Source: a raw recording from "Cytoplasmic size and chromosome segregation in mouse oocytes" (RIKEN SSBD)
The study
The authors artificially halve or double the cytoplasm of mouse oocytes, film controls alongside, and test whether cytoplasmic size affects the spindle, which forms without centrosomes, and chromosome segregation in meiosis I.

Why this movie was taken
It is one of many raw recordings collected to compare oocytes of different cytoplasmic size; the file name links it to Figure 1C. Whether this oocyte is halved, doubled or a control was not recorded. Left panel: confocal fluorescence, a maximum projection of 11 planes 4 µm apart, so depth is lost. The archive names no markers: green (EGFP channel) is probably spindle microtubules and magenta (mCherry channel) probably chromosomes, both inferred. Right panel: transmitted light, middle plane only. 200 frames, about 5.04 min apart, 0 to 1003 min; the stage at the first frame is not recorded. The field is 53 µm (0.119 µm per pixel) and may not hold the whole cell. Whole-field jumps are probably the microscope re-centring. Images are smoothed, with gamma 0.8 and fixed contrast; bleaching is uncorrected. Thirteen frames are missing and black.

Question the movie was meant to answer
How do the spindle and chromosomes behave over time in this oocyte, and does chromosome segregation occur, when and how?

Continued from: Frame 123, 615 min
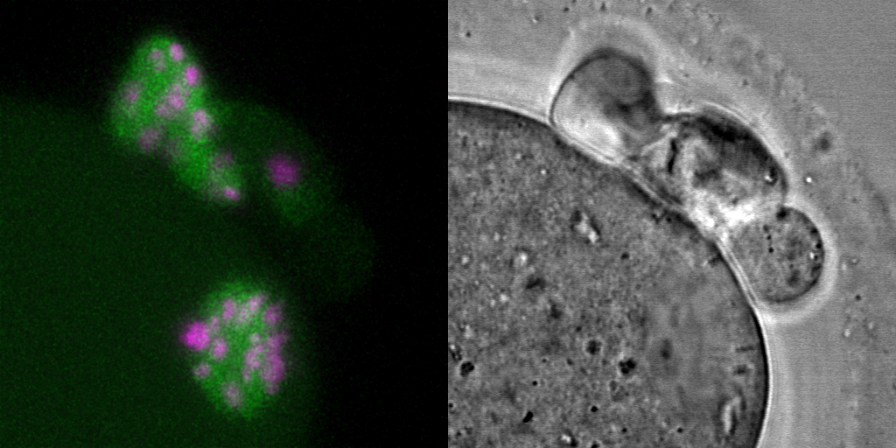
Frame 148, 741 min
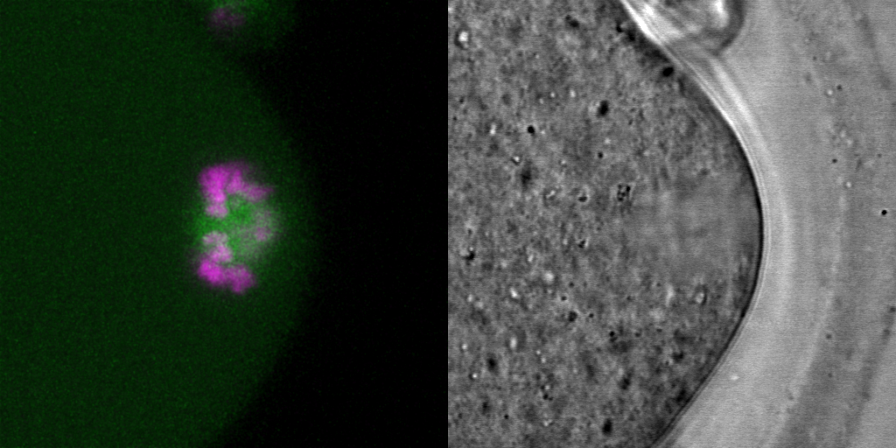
The oocyte gathers its chromosomes into a meiosis II belt or plate, without a second segregation. By 635 min they form a ring about 12–13 µm across, mostly pointing radially around a microtubule core. I count roughly 15–18 bodies, near the 20 expected after equal segregation, but overlap leaves this unproven. The ring looks oval by 655 min and a band only 5 µm thick at 675 min, as expected for a ring turning edge-on. At 741 min its chromosomes bunch at two ends around a hollow middle, about 16 by 9 µm; a tilted or loosened ring explains this better than anaphase II. Emi2 normally blocks APC/C here until fertilization.

The spindle has not yet elongated between two poles. At 675 min the band is edge-on, so a spindle axis would lie in view, yet the microtubule mass is only about 11 µm in both directions and lies mainly on the cortical side. Its brightest part fades over the next 5 min and the mass stays small, about 10–11 µm, to 741 min; it may be short of microtubules, though depth may contribute.

The cortex bulges over the spindle, probably through local actomyosin remodelling. At 635–655 min the polar body's chromosomes are strung through one mass, with no clearly isolated body, so the separation I described was probably temporary or an overlap effect.

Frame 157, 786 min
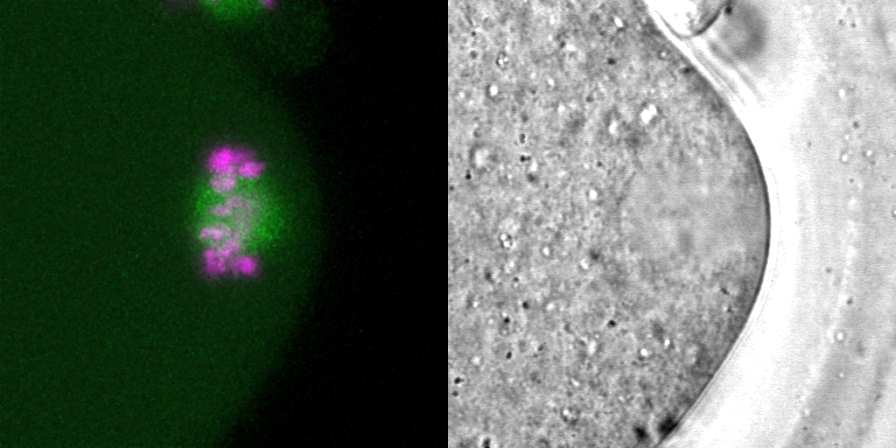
The oocyte is holding its meiosis II chromosomes in a loose belt, with no sign of anaphase II. The whole set stays 15–16 µm long for 45 min, with the centres of its two dense ends only about 10–11 µm apart, and several chromosome bodies remain between them throughout. Sister groups in anaphase would move apart and clear the middle, so a tilted ring still fits best: its ends look dense where chromosomes overlap in projection. This persistence is consistent with Emi2 restraining APC/C, though the movie cannot test that.

Alignment is still being adjusted. Small bodies stray toward the cortical side at 766–771 min and rejoin soon after, and the belt is slightly narrower by 786 min, which could also be rotation.

The microtubule mass stays small and nearly round, about 11 µm across, without focused poles. It looks clearer by 786 min, mainly on the cortical side, but the whole cytoplasm brightens with it, so this need not be new assembly. The belt runs roughly parallel to the cortex, so the spindle axis may point toward it, whereas mature mouse meiosis II spindles usually lie parallel to it. The cortical bulge and organelle-poor zone persist. The polar body is mostly out of view.

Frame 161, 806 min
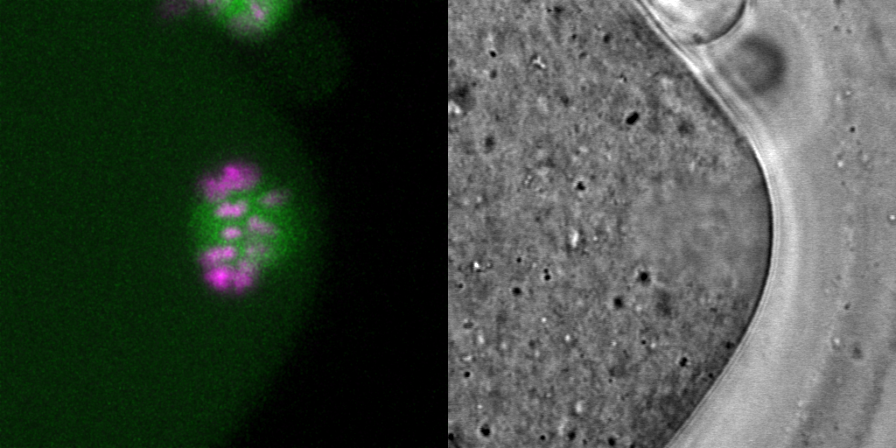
The oocyte is still holding its meiosis II chromosomes, without anaphase, but their arrangement has opened out. The two dense ends stay about the same distance apart, with the whole set still spanning 15–16 µm, while the belt broadens toward the cortex from about 8 to 11 µm. Several short, separate bodies now lie between the ends, many elongated toward the cortex, and they reposition every 5 min. By 806 min they look like two loose columns with microtubules between them, as expected if a ring is tilting to show its near and far sides. Weakening alignment is also possible. Microtubules spread more evenly among the chromosomes, still without clear poles. The organelle-poor cortical bulge persists.

The polar body, best seen at 796 min, keeps distinct condensed chromosomes in a microtubule mass, so it remains M-phase-like. A faint chromatin body repeatedly lies beside this mass, so my view that the earlier isolation was temporary was too firm, though it may not be the same body.

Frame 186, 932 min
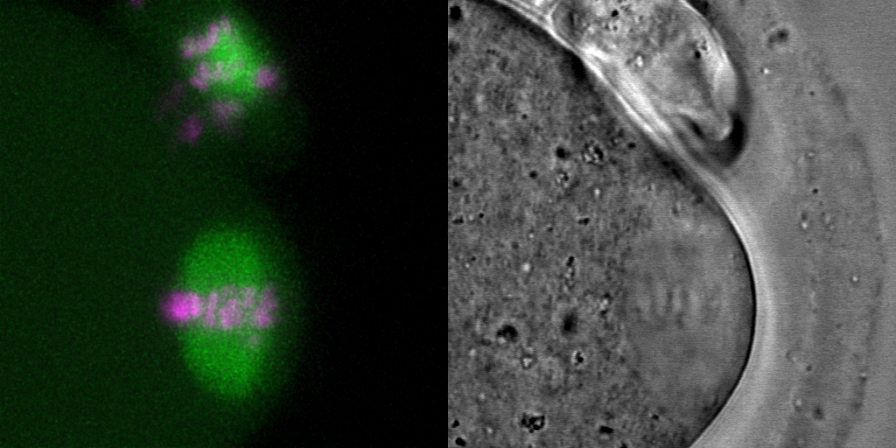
The oocyte has formed a bipolar meiosis II spindle, swung it parallel to the cortex and aligned its chromosomes in a metaphase plate, with no sign of anaphase II. From 806 to 837 min the microtubule mass lengthens from about 12 to 15–16 µm along an axis pointing at the cortex, with short caps on the inner and cortical sides of the chromosome band. Between 837 and 852 min its long axis turns through nearly 90°, carrying the band with it, while cortex and polar body keep their places: the spindle rotates within the cell. In other mouse oocytes the metaphase II spindle is actively held parallel to the cortex, with actin involved in its positioning (PMC8448345); what turns it here is not shown.

The turned spindle then grows from about 16–17 to 20–21 µm, with chromosome-free caps at both ends by 882 min. Its chromosomes, spread over 12–13 µm at 857–892 min, narrow to about 7 µm by 912 min and 5–6 µm by 932 min. Many now lie as bars along the axis, suggesting sister kinetochores under tension from opposite poles. Congression fits this, though turning about the spindle's cross-axis may contribute. A dense clump at the plate's inner end may be overlapping chromosomes or poorly aligned ones.

Several faint chromatin bodies stay outside the polar body's main microtubule mass, making lasting dispersal more likely, while its surface creases again.

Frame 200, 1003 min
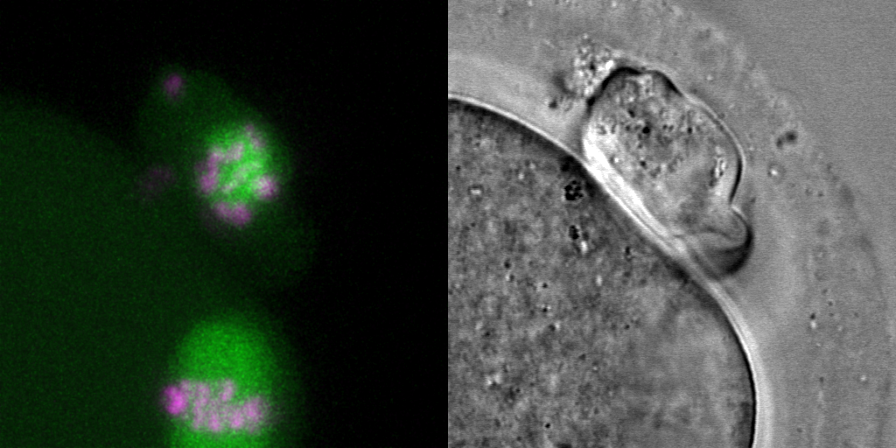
The oocyte is holding a bipolar meiosis II spindle to the end of the movie, over 8 h after anaphase I began, with no sign of anaphase II. The persistence of a chromosome band between two broad microtubule caps makes a genuine metaphase more secure than the single view at 932 min. The caps stay about 20–22 µm apart until re-centring crops the spindle at 1003 min. The band stays about 5–6 µm deep to 958 min, loosens to about 9 µm by 988 min, then tightens within 5 min to 6–7 µm, so chromosomes are probably oscillating or the plate is tilting. This steady state fits Emi2-mediated arrest, which the movie cannot test.

The dense clump at the plate's inner end persists but shrinks, favouring overlap that partly resolves, though poor alignment remains possible.

The polar body keeps condensed chromosomes around a compact microtubule mass without dividing. One chromatin body lies near its far end and a fainter one near its border with the oocyte. The homologues did segregate, but equal numbers remain unproven.

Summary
A mouse oocyte builds its spindle without centrosomes, then halves its chromosome set while keeping most of its cytoplasm. The markers, inferred to be microtubules and chromosomes, show it starting in prophase arrest with a nucleus and ringed nucleolus. Its nuclear envelope broke down at 10–15 min and a microtubule ball formed by 55 min, carrying scattered chromosomes. The ball's centre came from about 32 to 16 µm of the nearest visible cortex between 90 and 166 min, before any axis was visible, then slowly to about 10 µm. The ball became oval by 318–328 min and slimmed to about 25 by 16 µm. Chromosomes aligned at 438–444 min, scattered, then realigned by 489 min. Anaphase I began by 494 min, presumably through APC/C and separase. The spindle turned outward, its waist narrowed to about 4 µm by 519 min, and its microtubule bridge was gone by 580 min. Without re-forming a nucleus, the oocyte built a meiosis II spindle. This stayed small until about 806 min, lengthened pointing at the cortex, turned parallel to it at 837–852 min, and held a plate from 932 to 1003 min, consistent with Emi2-dependent arrest.

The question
The movie answers partly. Chromosomes do segregate in meiosis I: anaphase began between 489 and 494 min, about 8 h after envelope breakdown, following a long ball stage, late elongation and unstable alignment (438–489 min). Two groups were about 24 µm apart at 499 min and 28 µm at 504 min, with two lagging bodies that nearly rejoined opposite groups by 514 min. The frame at 519 min shows one set in the forming polar body and one in the oocyte. Equal segregation is not shown, because projection overlap prevents reliable counts. One oocyte of unrecorded size cannot reveal any effect of cytoplasmic volume.

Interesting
1. Alignment was lost at 449–464 min, then regained before anaphase. The spindle stayed 23–24 µm long throughout, so tilting toward an end-on view does not explain it. Unstable kinetochore attachments could. The scattering is well supported, its cause uncertain. Kinetochore tracking in 3D, with cold-stable microtubule and Mad2 imaging, would test it.

2. A dense chromatin clump sits at the retained set's inner edge at 615 min and the plate's inner end at 1003 min. The deeper lagging body at 504 min was larger and two-lobed, so an unseparated bivalent may have stayed in the oocyte. Confidence is low: overlap is equally plausible, continuity was not tracked, and the spindle made a quarter-turn in between. Chromosome spreads or 3D centromere counts would decide.

3. The polar body kept condensed chromosomes around a microtubule mass for hours, with stray chromatin bodies at 1003 min. It may retain CDK1 activity yet lack the means to divide. The M-phase-like state is fairly secure, and another oocyte of the set shows a similar one; the cause is speculative. A CDK1 sensor, CDK1 inhibition and spindle-pole staining would test this.

